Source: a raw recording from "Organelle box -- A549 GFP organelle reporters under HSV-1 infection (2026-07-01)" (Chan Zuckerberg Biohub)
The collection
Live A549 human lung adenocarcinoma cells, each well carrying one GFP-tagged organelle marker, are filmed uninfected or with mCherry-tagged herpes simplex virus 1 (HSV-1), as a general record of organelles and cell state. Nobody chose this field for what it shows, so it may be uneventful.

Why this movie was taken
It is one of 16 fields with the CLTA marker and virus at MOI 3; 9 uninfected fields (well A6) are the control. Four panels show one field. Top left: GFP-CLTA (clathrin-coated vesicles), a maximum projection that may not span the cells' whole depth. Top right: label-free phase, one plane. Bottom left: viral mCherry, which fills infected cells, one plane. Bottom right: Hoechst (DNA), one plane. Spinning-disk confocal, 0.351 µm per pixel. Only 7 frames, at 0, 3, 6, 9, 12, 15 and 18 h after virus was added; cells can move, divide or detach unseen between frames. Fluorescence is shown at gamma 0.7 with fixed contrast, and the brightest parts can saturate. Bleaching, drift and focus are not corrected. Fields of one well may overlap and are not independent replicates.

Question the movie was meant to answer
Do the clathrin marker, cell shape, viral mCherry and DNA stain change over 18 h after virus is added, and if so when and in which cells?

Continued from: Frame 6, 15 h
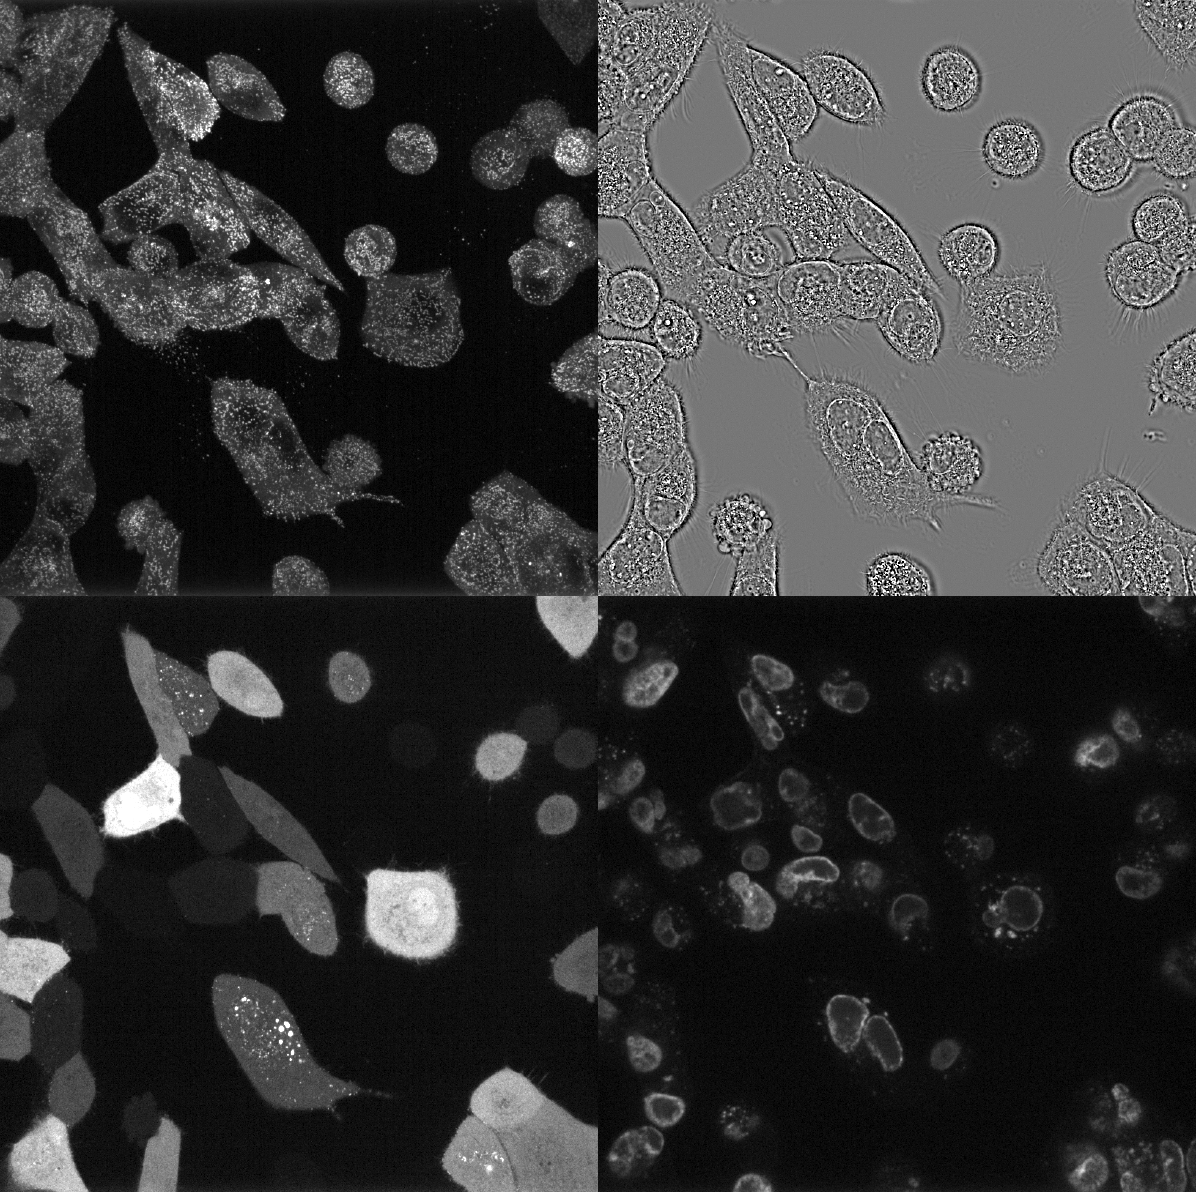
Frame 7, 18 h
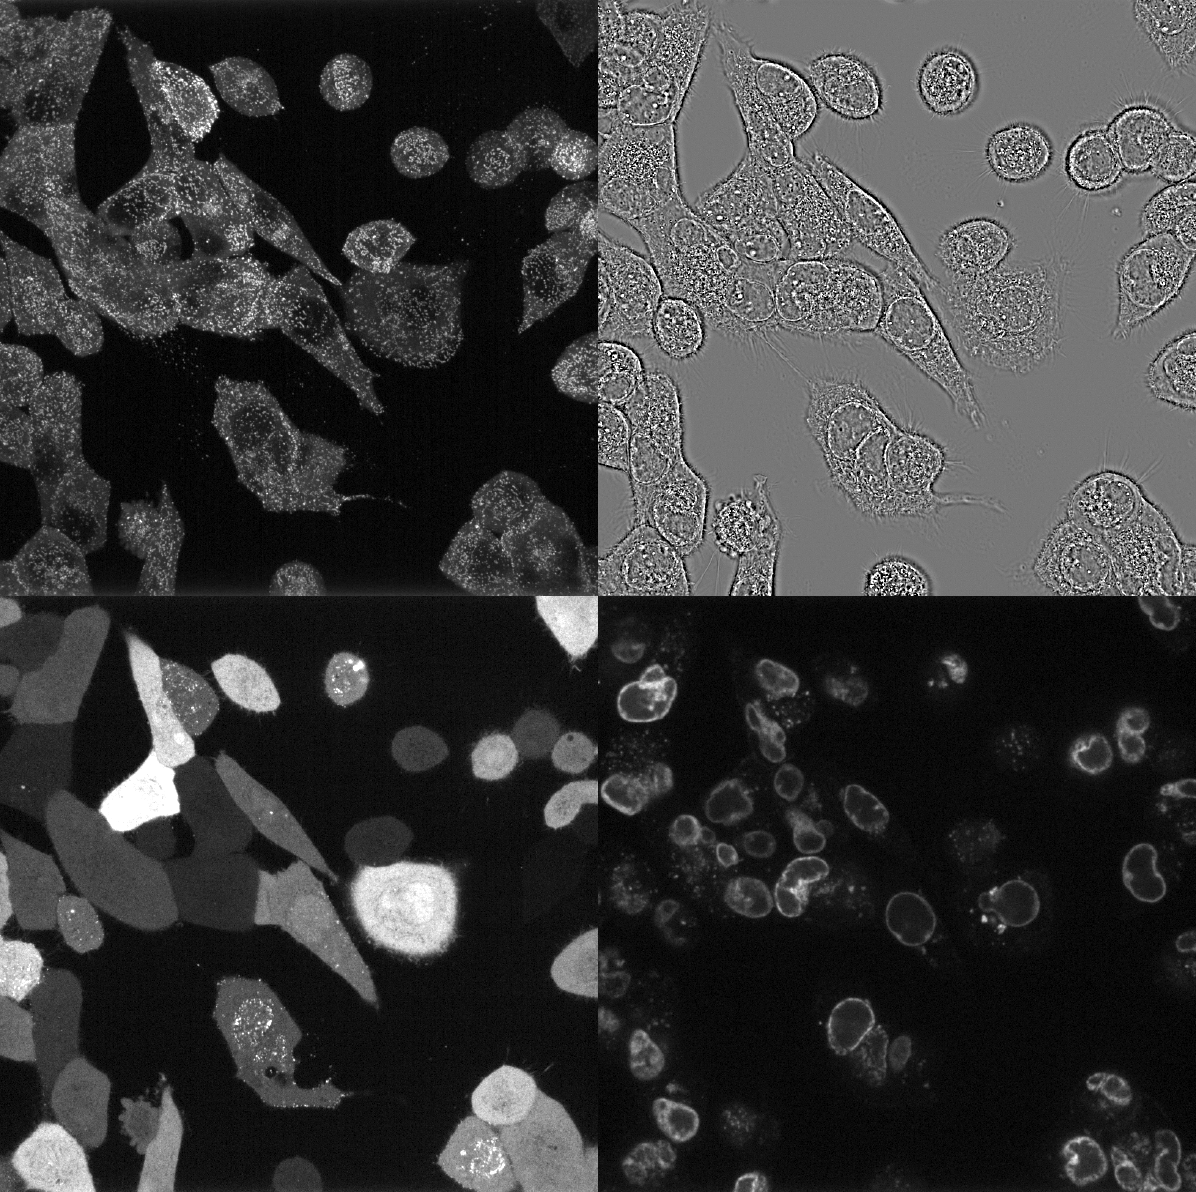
HSV-1 gene expression has reached almost every cell in the field, with mCherry above background over about 95% of the cell area, up from 78% at 15 h. Upper-left cells near background at 15 h and central-island cells that were then faint now carry uniform mCherry, and the narrow cell beside the strong GFP-CLTA cell has brightened sharply. Delayed onset still fits, but spread from earlier-infected cells is increasingly plausible.

In the probable fused cell the largest mCherry spots of 15 h are no longer distinct. Small spots, already numerous then, crowd over one nucleus, and more now line the cell edge; vesicles may have split or left the focal plane. Its upper nucleus keeps a crisp rim while the lower looks compressed and patchy. The shrunken cell beside it has stopped blebbing and pressed against it, yet its interior still excludes the reporter, so contact there has not produced fusion.

More nuclei show Hoechst rims around dim interiors, which stay rare in uninfected fields. One is in a newly spread, nearly mCherry-negative cell at the far right, so a rim may precede strong reporter or reflect flattening into focus; it is not proof of replication.

Clathrin puncta persist across all reporter levels, with contrast against the cell close to that in uninfected fields. Juxtanuclear clusters are sparse here but remain prominent in those fields, so infection or its shape change disperses the clusters without abolishing coats.

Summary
GFP-CLTA marks clathrin coats at the plasma membrane, Golgi and endosomes, while viral mCherry reports HSV-1 gene expression. At 0–3 h the A549 cells formed flat islands with clathrin puncta, juxtanuclear clusters and background mCherry. By 6 h many cells had rounded or narrowed, leaving retraction fibres, with mCherry barely detectable in about four. By 9 h the reporter was clear in about eight cells. It strengthened and recruited more cells at 12 and 15 h, reaching almost every cell by 18 h, at widely different levels. Staggered onset from the inoculum explains much of this; late secondary spread is possible.

From 9 h, more nuclei showed a dim interior inside a Hoechst rim, consistent with viral replication compartments displacing host chromatin. Contraction was partly reversible: some cells respread. One pair probably fused between 12 and 15 h, and a second may have. Clathrin puncta persisted throughout, while juxtanuclear clusters became sparser from 6–9 h. Two uninfected fields from another well instead kept spreading, kept their clusters and textured nuclei, and showed no mCherry.

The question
Largely yes, for this field. Viral mCherry rises from background at 0–3 h to 27% of cell area at 9 h and 95% at 18 h. Cell shape changes by 6 h: cover falls from 77% of the field at 3 h to 46% at 12 h, while the uninfected fields rise from about 60% at 0 h to over 90% at 18 h. Within the well, rounding does not follow reporter level: the brightest cells at 15–18 h are spread, and several dim ones are round. Hoechst shifts from textured nuclei towards rimmed, dim ones at 9–18 h, mostly but not only in positive cells. Hoechst brightness falls by about 60%, against about 35% in the uninfected fields, so bleaching explains only part. Clathrin coats persist at all reporter levels; loss of juxtanuclear clusters is specific to the virus well but may follow cell shape. The controls tie these changes to inoculation, without separating virus from anything else in the inoculum.

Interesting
1. The bright respread cell concentrates mCherry in its nucleus from 12 h to 18 h, where Hoechst is excluded from the interior; at 9 h the two compartments were even. The reporter may enter space vacated by chromatin. The pattern is clear, its cause uncertain; ICP8 staining with confocal z-stacks would test it.

2. The probable fused cell gains large and small mCherry spots around and over its nuclei by 15 h; by 18 h the largest are no longer distinct and small ones crowd one nucleus and the cell edge, while the neighbour pressed against it excludes mCherry. Lysosomes or autophagic vesicles may be splitting or leaving focus. Confidence is moderate for the redistribution and low for identity and fusion. LAMP1 and LC3 markers, a membrane dye and imaging every few minutes would help.

3. Many cells contract by 6 h, before clear mCherry, and some respread while strongly positive. Uninfected fields filmed the same way do not contract, which argues against imaging stress and leaves early infection or another effect of the inoculum. The timing is well supported, the cause is not. UV-inactivated virus and virus-free inoculum, with ICP4 staining at 6 h, would separate these.

